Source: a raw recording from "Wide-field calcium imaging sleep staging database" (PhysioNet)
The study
A collection of widefield GCaMP recordings from 12 mice at 16.81 Hz, in 10 s epochs scored by the authors as wake, NREM sleep, REM sleep or artefact. As its name says, the database is for sleep staging from calcium imaging.

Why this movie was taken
It is one recording of many, mouse Ms7. This minute was picked to hold a change of state if there was one, not for what it shows, so it may be uneventful. Authors' scores: NREM sleep 0-30 s, awake 30-60 s, in 10 s steps, so the exact moment of any change is not given. No stimulus or treatment is stated. One panel shows the whole dorsal cortex, front apparently up; single cells are not resolved. GCaMP reports calcium: mid-grey is baseline, white +2.4%, black -2.4%, with one contrast throughout; outside the brain is black. The whole-brain mean appears to have been removed, so shared slow waves are hidden and regions can look opposed. There are 504 frames over 60 s (about 0.12 s apart), each the mean of 2, enlarged 4-fold. Spatial scale, exact genotype and GCaMP version are not given.

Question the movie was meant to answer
Does the pattern of cortical calcium activity differ between epochs scored as different states, and if so where and how?

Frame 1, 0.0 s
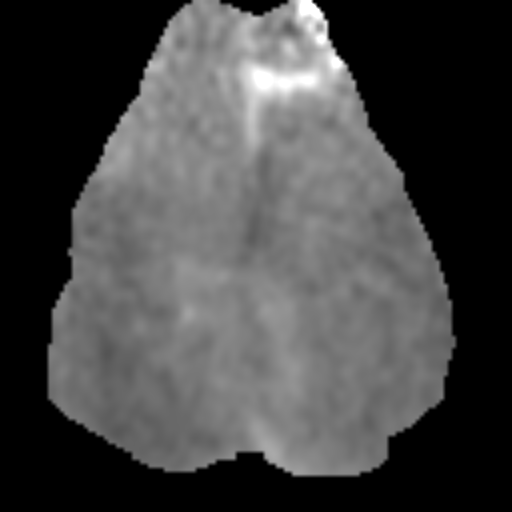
The dorsal cortex of this mouse, both hemispheres from the frontal pole back to visual and retrosplenial areas, is being watched through GCaMP, which brightens when calcium enters active neurons. Each point pools many cells and their processes, weighted toward the superficial layers. In other work, NREM neurons alternate together between firing and silence, producing slow waves that often travel across cortex. In wakefulness, neuromodulators such as acetylcholine and noradrenaline suppress that alternation, and activity becomes more regional and tied to movement and sensation. The recording asks whether such a difference is visible between the epochs scored NREM and wake.

The authors score this moment as NREM, but one frame cannot confirm that, and a wave shared by the whole cortex would have been subtracted. Most of the cortex sits near baseline, with medial posterior cortex, probably including retrosplenial areas, only faintly above lateral cortex. The strongest signal is a sharp band across the front of one hemisphere that turns back along the midline, where a darker strip continues it. This follows the expected course of the rostral vein and sagittal sinus, and is so narrow and one-sided that blood-volume change or slight brain movement is likelier than neuronal firing.

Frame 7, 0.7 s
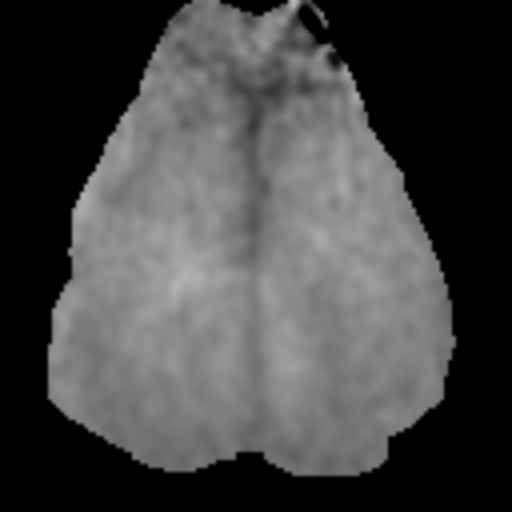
The midline venous system reverses its signal within about half a second, while the neuronal pattern in cortex changes little. The strip along the rostral vein and front of the sagittal sinus fades by 0.4-0.5 s, then falls below baseline, until a dark line follows almost the whole midline. Reversal along this vascular course still argues against local firing.

One possibility is changing blood volume or slight brain movement. Another follows from the subtraction of the whole-brain mean: blood in the sinus carries no GCaMP, so if cortical neurons became active together, the sinus would lag and look dark. The reversal may therefore be an indirect trace of a hidden shared up-swing, as NREM slow waves would produce, but this movie cannot establish that.

Lateral cortex rises slightly on both sides, nearly matching the medial posterior areas, and a faint patch persists in probable medial parietal or somatosensory cortex of one hemisphere. No clear travelling wave is visible.

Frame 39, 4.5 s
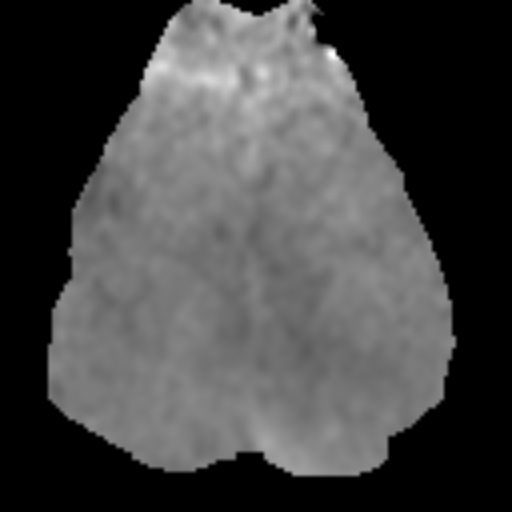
The large veins dominate this interval too, while cortical neurons show only a weak shift in regional balance. The rostral vein on one side and the front of the sagittal sinus fall sharply by 1.3 s, recover mostly by 2.6-3.2 s, and then the vein of the other hemisphere appears bright at 3.2 and 4.5 s, but not at 3.9 s. Subtracting a shared neuronal up-swing should lower the sinus about equally along its length, so the much deeper drop at the front weakens my earlier suggestion as a full explanation. Changing blood content, which absorbs light, or brain movement is likelier; the paired bright and dark flanks beside the anterior midline at 3.9 s particularly suggest a small shift.

Medial parietal and probable retrosplenial cortex, slightly raised earlier, dip slightly below frontal cortex on both sides by 4.5 s. This could be neurons there becoming relatively less active, but haemodynamics could do the same. Nothing here clearly marks NREM.

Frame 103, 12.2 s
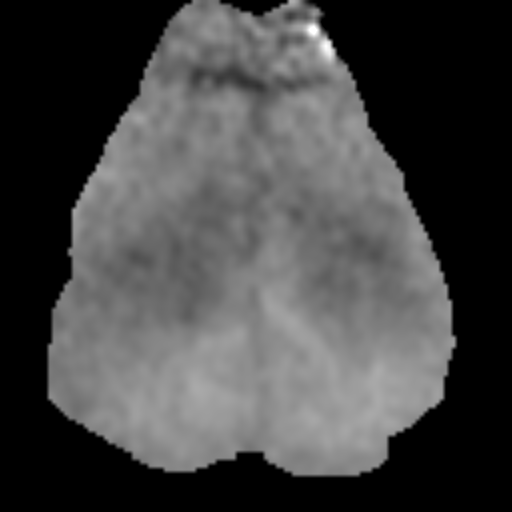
Cortical neurons now show a clearer regional pattern, matched across the hemispheres. The dip in medial parietal and retrosplenial cortex deepens at 5.8 s, more on one side, eases near 7 s, briefly returns at 7.6 s and fades by 8.3 s. Lateral posterior cortex then falls on both sides between 8.3 and 9.1 s, and over the next two seconds the low zone settles into probable somatosensory and parietal cortex at about -0.5%. From 9.7 s, visual areas and then retrosplenial cortex rise above the mean, and the contrast of about 1% is strongest between 11 and 12.2 s.

Symmetry over such large territories suggests that callosal connections or shared thalamic and neuromodulatory input coordinate the neurons, although slow blood-volume change could contribute. With the mean removed, somatosensory neurons need not be silent, only less active than the rest. The low zone moves over seconds, more slowly than a single travelling slow wave is expected to, so the pattern alone does not identify NREM.

The rostral veins stay bright together from about 4.5 to 9.4 s and are dark together at 12.2 s, so the one-sidedness noted at the start does not hold; changing venous blood content is a likely cause.

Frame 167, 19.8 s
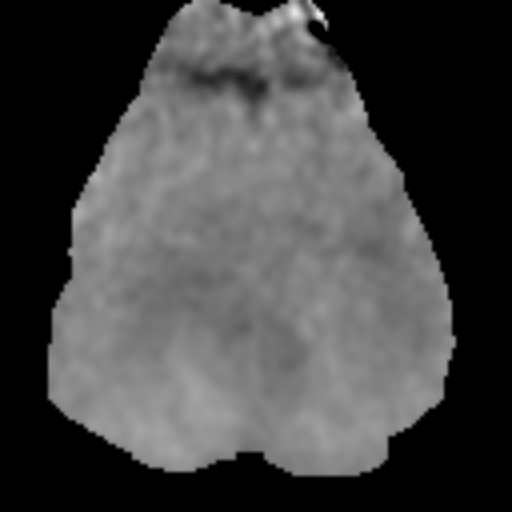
Somatosensory and parietal neurons swap their standing with the rest of cortex, reversing the earlier regional pattern and then losing it. Their zone stays below the mean on both sides through 14.7 s, when frontal cortex is raised, with the retrosplenial and medial posterior areas no longer raised at 13.5 s. By 16.0 s the zone is nearing the mean while the back of visual cortex has fallen to about -0.4%, and at 16.6-17.3 s probable somatosensory-parietal patches are raised on both sides, with lateral frontal cortex low. By 19.8 s a weaker, less symmetrical dip returns in medial parietal and retrosplenial cortex.

The switch takes between one and two seconds, and one hemisphere crosses the mean about half a second before the other. Callosal conduction is expected to be much faster than that, so separate thalamic drive, or a slow wave of activity reaching the two sides in turn, fits better; slower haemodynamics may contribute.

One rostral vein stays dark throughout, but the other swings with the confluence from dark at 14.0 s to bright at 15.2-15.6 s and back, just before the reversal, so a vascular contribution cannot be excluded. The epochs remain scored NREM, and nothing here indicates arousal.

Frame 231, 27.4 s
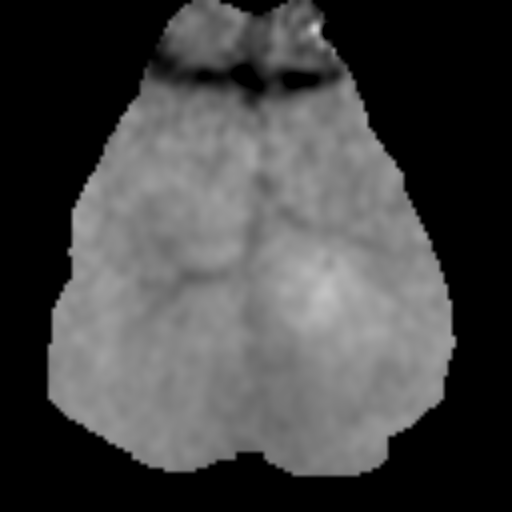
Neurons in somatosensory and parietal cortex pass from a dip shared by both hemispheres to a rise on one side only. At 21.1 s the dip returns strongly on both sides while visual areas stand above the mean, closely matching 12.2 s, so this opposition recurs during scored NREM. It weakens by 23.6 s, lasting until about 24.5 s in one hemisphere. From about 24 s, parietal and probable posterior somatosensory cortex of the other hemisphere rises, reaching about +0.9% by 26.5 s and staying there through 27.4 s, as a tighter patch by then, while visual cortex on both sides returns to the mean. Callosal coupling therefore does not keep the two sides matched. Local NREM activity or one-sided sensory input could be responsible, but behaviour is not shown.

Branching surface veins begin to separate from the tissue at about 20 s and darken gradually, standing out by 24.9 s. By 27.4 s both rostral veins and the confluence are very dark together for the first time, although the anterior sinus behind them is much less dark than at 1.3 s. Rising blood content could darken the branches, as could a cortex-wide calcium rise hidden by mean subtraction. Neither establishes approaching arousal.

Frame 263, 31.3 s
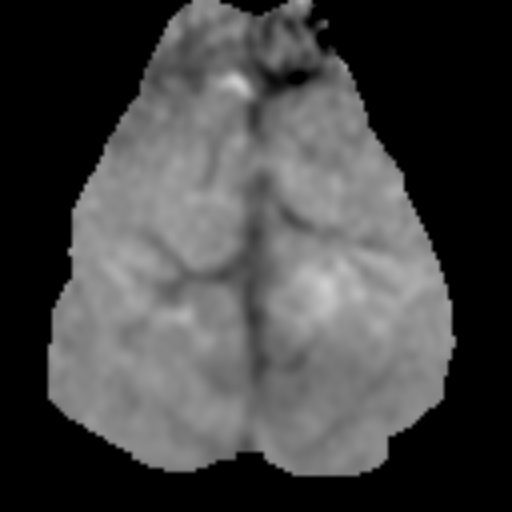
Parietal-posterior somatosensory neurons gain a counterpart in the other hemisphere, and the venous system is then abruptly disturbed, close to the scored switch from NREM to wake. The one-sided patch persists, while lateral cortex ahead of it dips from about 28.3 to 29.3 s. From about 29.3 s a smaller focus grows at the mirror-image site and is clear by 30.3 s. Its start before the venous jolt makes local neuronal activity plausible. By 30.7 s the larger patch reaches about +1.2% and streaks of lateral somatosensory cortex rise on both sides; neurons there could be receiving limb or whisker input, but behaviour is not shown.

From 30.5 s the confluence and one rostral vein plunge below the scale, and the sagittal sinus and its branches darken within about a quarter of a second. At 30.8-31.0 s the middle and back of the sinus instead turn bright, and by 31.1-31.3 s they are dark again; medial posterior cortex on the patch side dips over the same reversals. A hidden cortex-wide calcium rise could darken the sinus but would not reverse it this fast. Brain movement or displaced venous blood is likelier, since in other work even twitches raise intracranial pressure (PMC8802326). Arousal is plausible, but the scores, not these frames, establish it.

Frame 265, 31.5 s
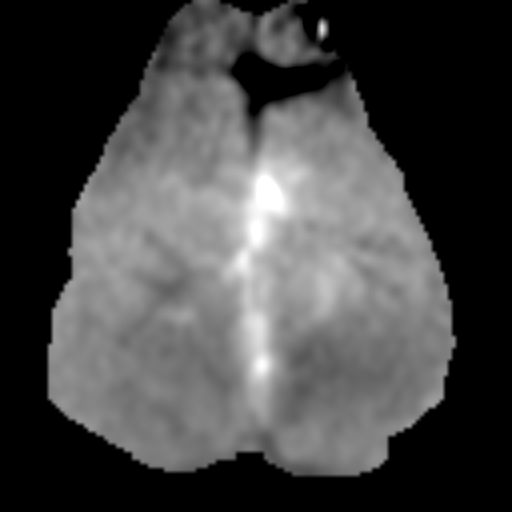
The two ends of the venous system swing in opposite directions again, more strongly, within about a quarter of a second. The rostral veins on one side and the anterior confluence plunge below the scale by 31.4 s, while the sagittal sinus behind them loses its darkness and is strikingly bright by 31.5 s, including the stump of a side branch. A shared calcium swing hidden by mean subtraction cannot push both ends oppositely, and the speed outpaces typical neurovascular responses. A mechanical cause is likelier, perhaps body movement close to the scored awakening that shifts the brain or displaces venous blood, but the body is not visible.

Cortical neurons change more modestly. The parietal-posterior somatosensory patch persists at 31.4 s, then weakens, while medial posterior and visual cortex behind it dips further. Relative inactivity there is possible, but the dip deepens as the sinus brightens, so movement makes it uncertain.

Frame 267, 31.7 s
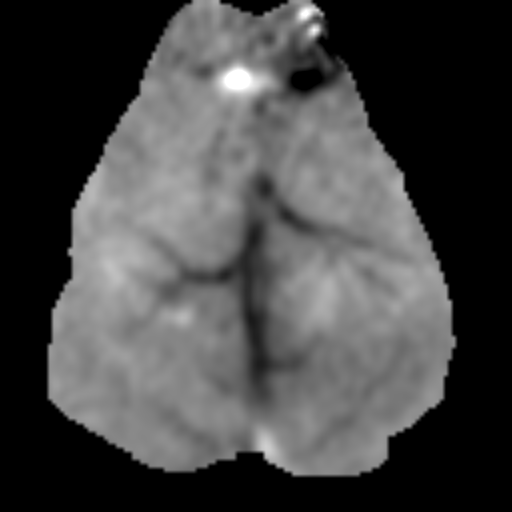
The venous system reverses again within a quarter of a second, while the active cortical patches largely hold. The sagittal sinus loses its brightness by 31.6 s, when tributary veins are already darkening on both sides, and by 31.7 s sinus and tributaries form one dark tree. The rostral veins do the opposite: one side of the confluence swings bright at 31.7 s, the other partly recovers.

A sideways brain shift should give the sinus a bright flank beside its dark one, and none is clear, so veins refilling with light-absorbing blood, or brain tissue moving in depth, seems likelier. Pressure swings from body movement or breathing could drive either, but neither is visible.

The parietal-posterior somatosensory patch and its small counterpart persist through this reversal, so local neuronal activity remains plausible there, and lateral somatosensory cortex opposite the larger patch rises slightly. Behind the larger patch the posterior dip eases by about half as the sinus flips, whereas cortex right beside the sinus darkens with it. Both fit a vascular or mechanical origin better than neuronal quiet.

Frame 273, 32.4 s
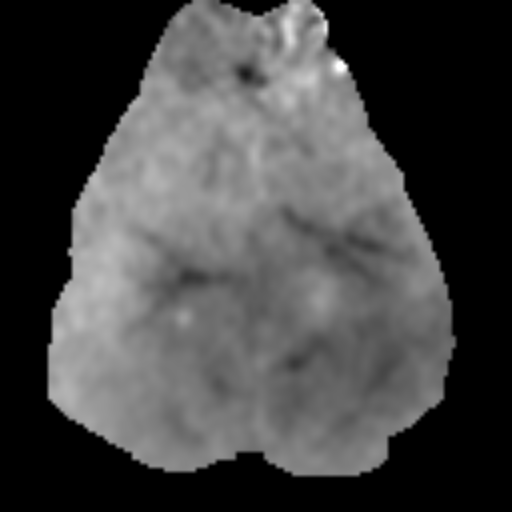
The venous swings calm at the front, while a broad imbalance between cortical regions builds behind. The paired rostral-vein extremes largely collapse by 32.0 s, as if the strongest movement or blood displacement is ending. The sagittal sinus still flickers, fading by 31.8-32.0 s, darkening at 32.1 and 32.3 s and nearly vanishing by 32.4 s, yet its tributaries stay dark throughout. Breathing or small movements could drive the sinus, whereas a sustained rise in venous blood, or a hidden cortex-wide calcium rise, could keep the tributaries dark.

Visual and medial posterior cortex falls below the mean, mainly in the larger patch's hemisphere, while frontal cortex and the opposite lateral somatosensory cortex stand higher. Neurons in sensorimotor areas may be more active around awakening, but the dip eases when the sinus darkens at 32.1 s and deepens as it clears, so movement or blood probably contributes. The larger parietal patch weakens; its small counterpart remains.

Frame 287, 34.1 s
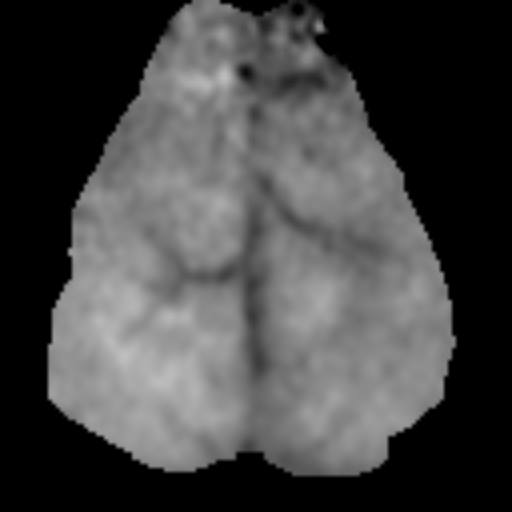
Cortical activity swings back toward posterior areas as the venous tree settles into a steadier state. Visual and medial posterior cortex is still low in the larger patch's hemisphere through about 33.2 s, then recovers. By 34.1 s parietal and visual areas of both hemispheres stand above the mean, more so opposite the larger patch, while lateral frontal cortex there slips below. Both parietal patches now blend into wider raised zones. Neurons in these areas may be receiving more sensory or arousal-related input in scored wake, though a slow change in blood volume could also contribute.

The sagittal sinus is dark at 32.7 s, pales partly until about 33.2 s, and then stays dark with its tributaries, as sustained venous filling or a hidden cortex-wide calcium rise would predict. The posterior recovery begins as the sinus darkens for good, so the two remain linked, and part of that recovery may not be neuronal. The rostral veins and anterior sinus flare at 32.7 s, fade, and darken on one side by 34.1 s, so movement or blood displacement probably continues at the front.

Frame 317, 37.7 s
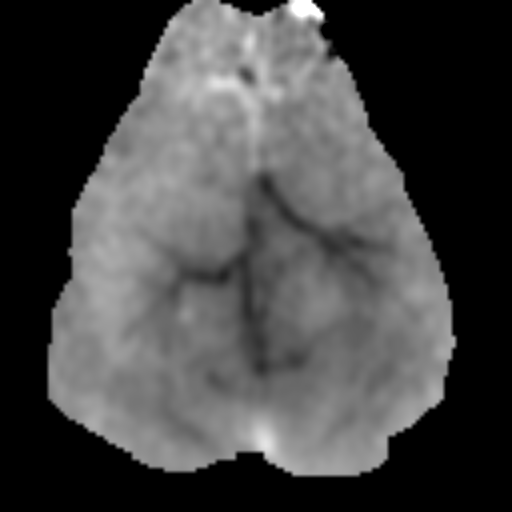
Cortical activity shifts gradually away from posterior areas while the draining veins keep diverging from the tissue. The raised parietal and visual zone opposite the larger patch fades between 35 and 37 s, and by 37.7 s retrosplenial and medial visual cortex lie below the mean on both sides, with frontal and lateral somatosensory cortex higher mainly opposite the larger patch. Neurons may be less active there in scored wake, but this slow drift around the draining veins could equally reflect blood volume. The larger parietal patch holds through 37.1 s, then weakens.

The tributary veins darken steadily to about 1% below their surroundings and further branches emerge at the back from 34.7 s. Meanwhile the anterior sinus turns from dark to bright, and the posterior midline tip brightens from 35.3 s. A hidden calcium rise should darken the whole sinus, so it cannot alone explain this tree. In other work, sleep-dilated arterioles constrict and blood volume falls on waking (PMC7758068), but venules did not share the sleep-related changes (PMC9941497); shrinking arterioles and capillaries could brighten tissue and leave veins relatively dark, though that is a guess. The dark rostral vein is deepest near 34.5 s, then recovers.

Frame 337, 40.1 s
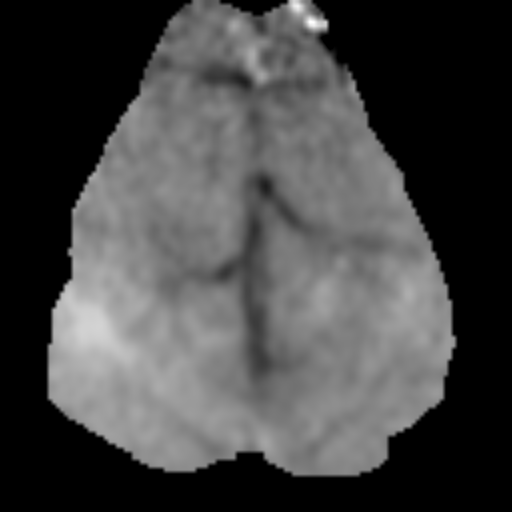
Neurons in lateral posterior cortex opposite the larger parietal patch become relatively more active, in an area at the probable border of somatosensory and auditory cortex. Their signal is above the mean by 38.5 s, persists and tightens slightly farther back by 40.1 s, with only a weak rise in the other hemisphere. Sound or whisker input during scored wake could do this, but neither is recorded. Its distance from the large veins makes local activity plausible.

Retrosplenial and medial visual cortex, lowest near 38.1 s, recovers toward the mean by 39.7-40.1 s as the fine tributary veins fade. Their joint recovery favours blood volume as a contributor to the earlier dip, though neurons may also be becoming more active.

The sagittal sinus stays dark, and its front turns from bright to dark by 40.1 s. The rostral veins form a bright-dark pair at 38.9-39.2 s, then both darken within 0.4 s of 39.7 s, so brain movement or displaced blood probably persists there.

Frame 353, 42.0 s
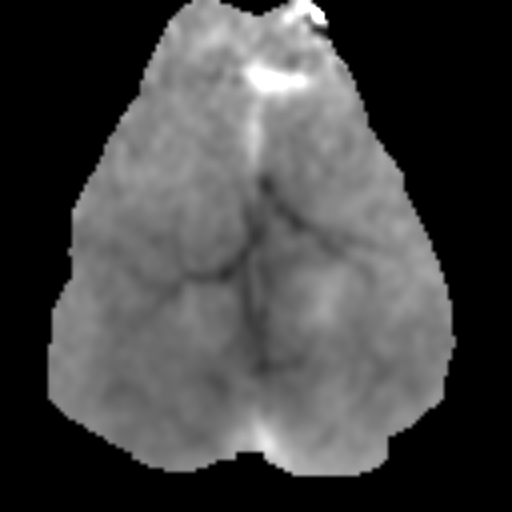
Cortical activity swings away from posterior areas again, and the veins change with it. The raised lateral patch near the somatosensory-auditory border falls to half its height by about 40.9 s, having stayed above half for about 2.6 s, and is gone by 42.0 s; sustained rather than momentary input would fit that. The larger parietal patch in the other hemisphere becomes clearer by 41.4-41.6 s and holds. By 42.0 s the surrounding visual and parietal cortex lies below the mean, most widely opposite that patch, while frontal cortex is higher.

The confluence and one rostral vein darken deeply at 40.4 s, recover over the next second, then flare with the anterior sinus by 42.0 s. The posterior midline tip brightens too, while tributaries spread and the middle sinus keeps dark edges around a paler core.

This repeats the combination at 37.7 s, but mostly within 0.6 s, so my guess of slow vessel constriction cannot explain it alone. Brain movement or displaced venous blood during scored wake probably contributes, and the broad posterior dip may not be neuronal. The compact parietal patch does not dip with it and may be neuronal, although it lies among the darkened veins and could be partly vascular.

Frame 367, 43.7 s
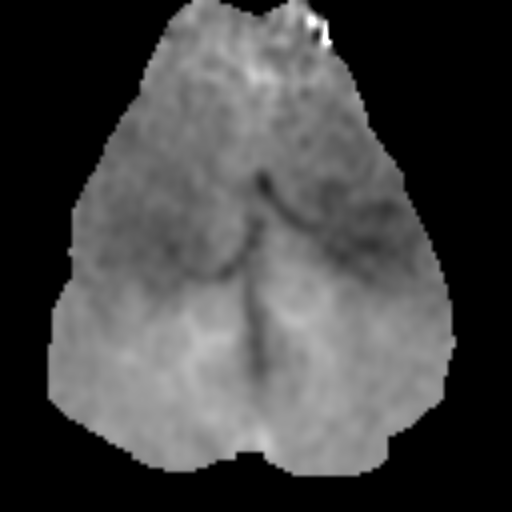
Neurons in somatosensory and visual-parietal cortex move into opposition on both sides over a little more than a second. The earlier posterior dip starts to lift at about 42.4 s and evens out by 42.8 s, when lateral somatosensory cortex is already beginning to fall; it deepens through 43.7 s, to about -1.0% in the larger patch's hemisphere and -0.65% opposite. Visual, parietal and retrosplenial cortex rises to about +0.5% over the same interval, absorbing the compact patch. The matched territories favour coordinated neuronal activity, perhaps through thalamic or callosal input. In the larger patch's hemisphere, however, the sharp rear border of the low zone follows a tributary vein, so blood volume could contribute.

This resembles the pattern at 12.2 and 21.1 s in scored NREM, so the opposition is not specific to that state here. Visual drive or less somatosensory input during quiet wakefulness could produce it, as could a brief sleep-like lapse within a 10 s epoch, but neither can be tested.

The anterior sinus flare outlasts the posterior dip and fades mainly from about 43.1 s, weakening my suggestion that one mechanical cause explained both.

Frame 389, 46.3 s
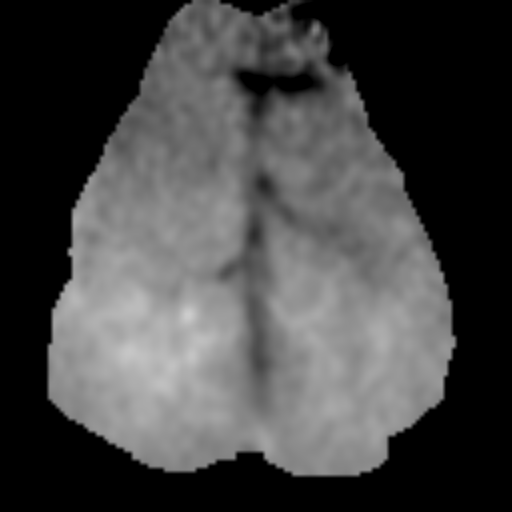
The low phase of somatosensory neurons spreads forward into probable motor and frontal cortex, then ends unevenly. In both hemispheres the fall reaches frontal cortex about 0.6 s after somatosensory cortex, and the trough passes forward over roughly 0.5 s on the larger patch's side and 1.2 s opposite, as expected of closely connected sensory and motor areas. Opposite the patch, somatosensory cortex largely recovers by 44.5 s while frontal cortex ahead of it is still at its lowest, about -0.6%. The stronger side stays low, narrowing to posterior somatosensory cortex by 45.4-45.8 s and nearly levelling by 46.3 s. Medial visual-parietal cortex is highest around 44.5-45.0 s, near +1%, then evens out, remaining raised mainly opposite the larger patch.

Somatosensory cortex on the stronger side is low for about 3.2 s. In other work, silent periods average about 0.12 s in mouse NREM and only occasionally exceed 1 s (PMC9942432), so one sleep-like lapse is a less likely explanation; a slower, forward-moving change in sensorimotor drive, or blood volume, fits better.

The venous confluence, bright at 44.1 s, is dark in places by 44.5 s and plunges between 45.8 and 46.3 s without a comparable cortical jump, so movement or displaced blood is likelier there.

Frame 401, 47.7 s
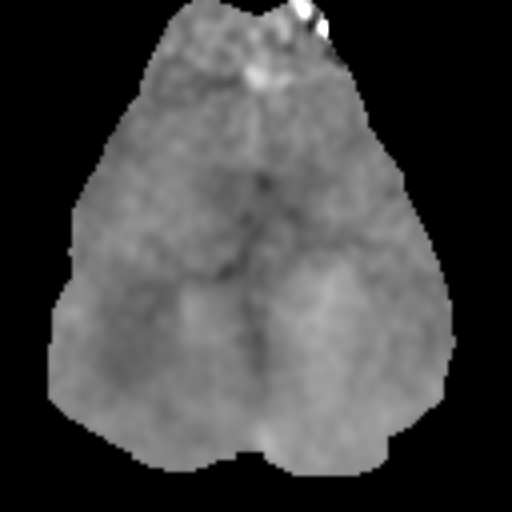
Posterior neurons swap their hemispheric balance within about a second. Opposite the larger patch, the raised visual-parietal zone evens out by 46.8-47.2 s, then its lateral part, probably lateral visual and adjoining somatosensory cortex, falls below the mean by 47.5 s and further by 47.7 s. Only the small medial parietal focus there stays raised. In the other hemisphere, parietal cortex rises from about 47.0 s and the rise extends back into visual cortex. Because the medial focus holds while its lateral neighbour falls, these areas appear to be driven separately, perhaps by different thalamic or cortical inputs during scored wake. One-sided sensory input is possible but unrecorded.

The venous confluence stays deeply dark until 46.8 s, recovers, and is bright by 47.5 s, while the sinus behind it fades less. A shared calcium fall hidden by mean subtraction could lighten all veins, but this uneven reversal also needs local blood displacement or movement. Medial frontal-sensorimotor cortex dips on both sides by 47.7 s, too newly to interpret.

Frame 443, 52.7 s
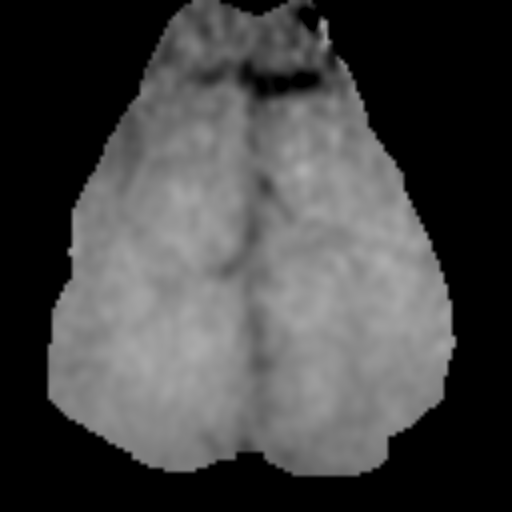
Sensorimotor neurons pass through brief low phases before cortex levels out. The new medial dip strengthens on both sides by 48.5 s and joins the lateral posterior dip opposite the larger patch. The medial dip mostly fades by 49.4 s, while the lateral posterior dip only weakens and is still present at 50.2 s. Lateral somatosensory and probable motor cortex of both hemispheres then falls together within about 0.7 s, reaching about -0.9% at 51.1 s. The two sides fall in step, which favours a shared input over a wave crossing from the posterior dip. This zone is only partly recovered at 51.9 s and clears by about 52.5 s, last opposite the larger patch. Changing sensorimotor drive in scored wake could do this.

The venous confluence and anterior sinus flare at 48.5 and 51.1 s, alongside these dips and a bright posterior midline tip, then plunge by 52.7 s as most cortex stands mildly raised. Mechanical or blood-volume changes may therefore contribute to the dips. Because the mean is removed, the deep frontal and venous drop could itself lift the rest, so the final even rise is not good evidence of cortex-wide activation. The middle sinus stays dark, so the front again varies separately.

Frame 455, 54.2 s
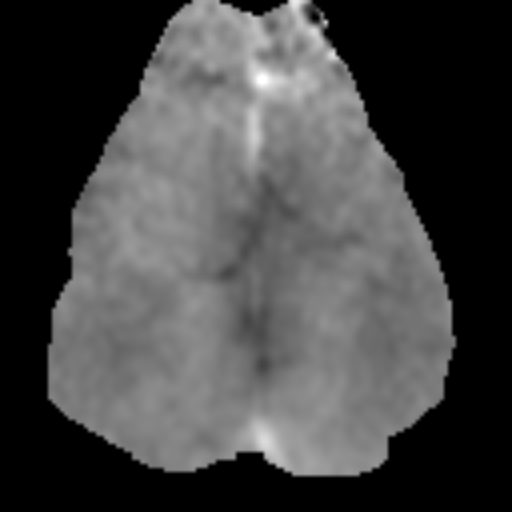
Sensorimotor and posterior cortex loses its even rise over about a second, as the venous pattern of 37.7, 42.0, 48.5 and 51.1 s returns. The rise declines gradually, medial cortex beside the middle sinus dips from about 53.7-53.9 s, and by 54.2 s lateral posterior cortex, probably lateral visual and adjoining sensory areas, falls to about -0.3% on both sides. Such matched territories could be neurons sharing a drop in input, but the dip is too new to judge.

The vessels change together rather than one after another. The posterior midline tip, the sinus just behind the confluence and the confluence itself all begin to rise from about 53.2 s; the tip leads by only about a quarter of a second and the other two move in step, although the confluence, starting lowest, looks bright only at 54.2 s. Tributaries sharpen by 53.9 s. One shared change along the midline, such as venous blood redistribution or brain movement, could produce this, although neither is measured.

At 53.2 s the confluence plunges and then eases with little cortical change, weakening my suggestion that the venous drop lifted the rest through mean subtraction.

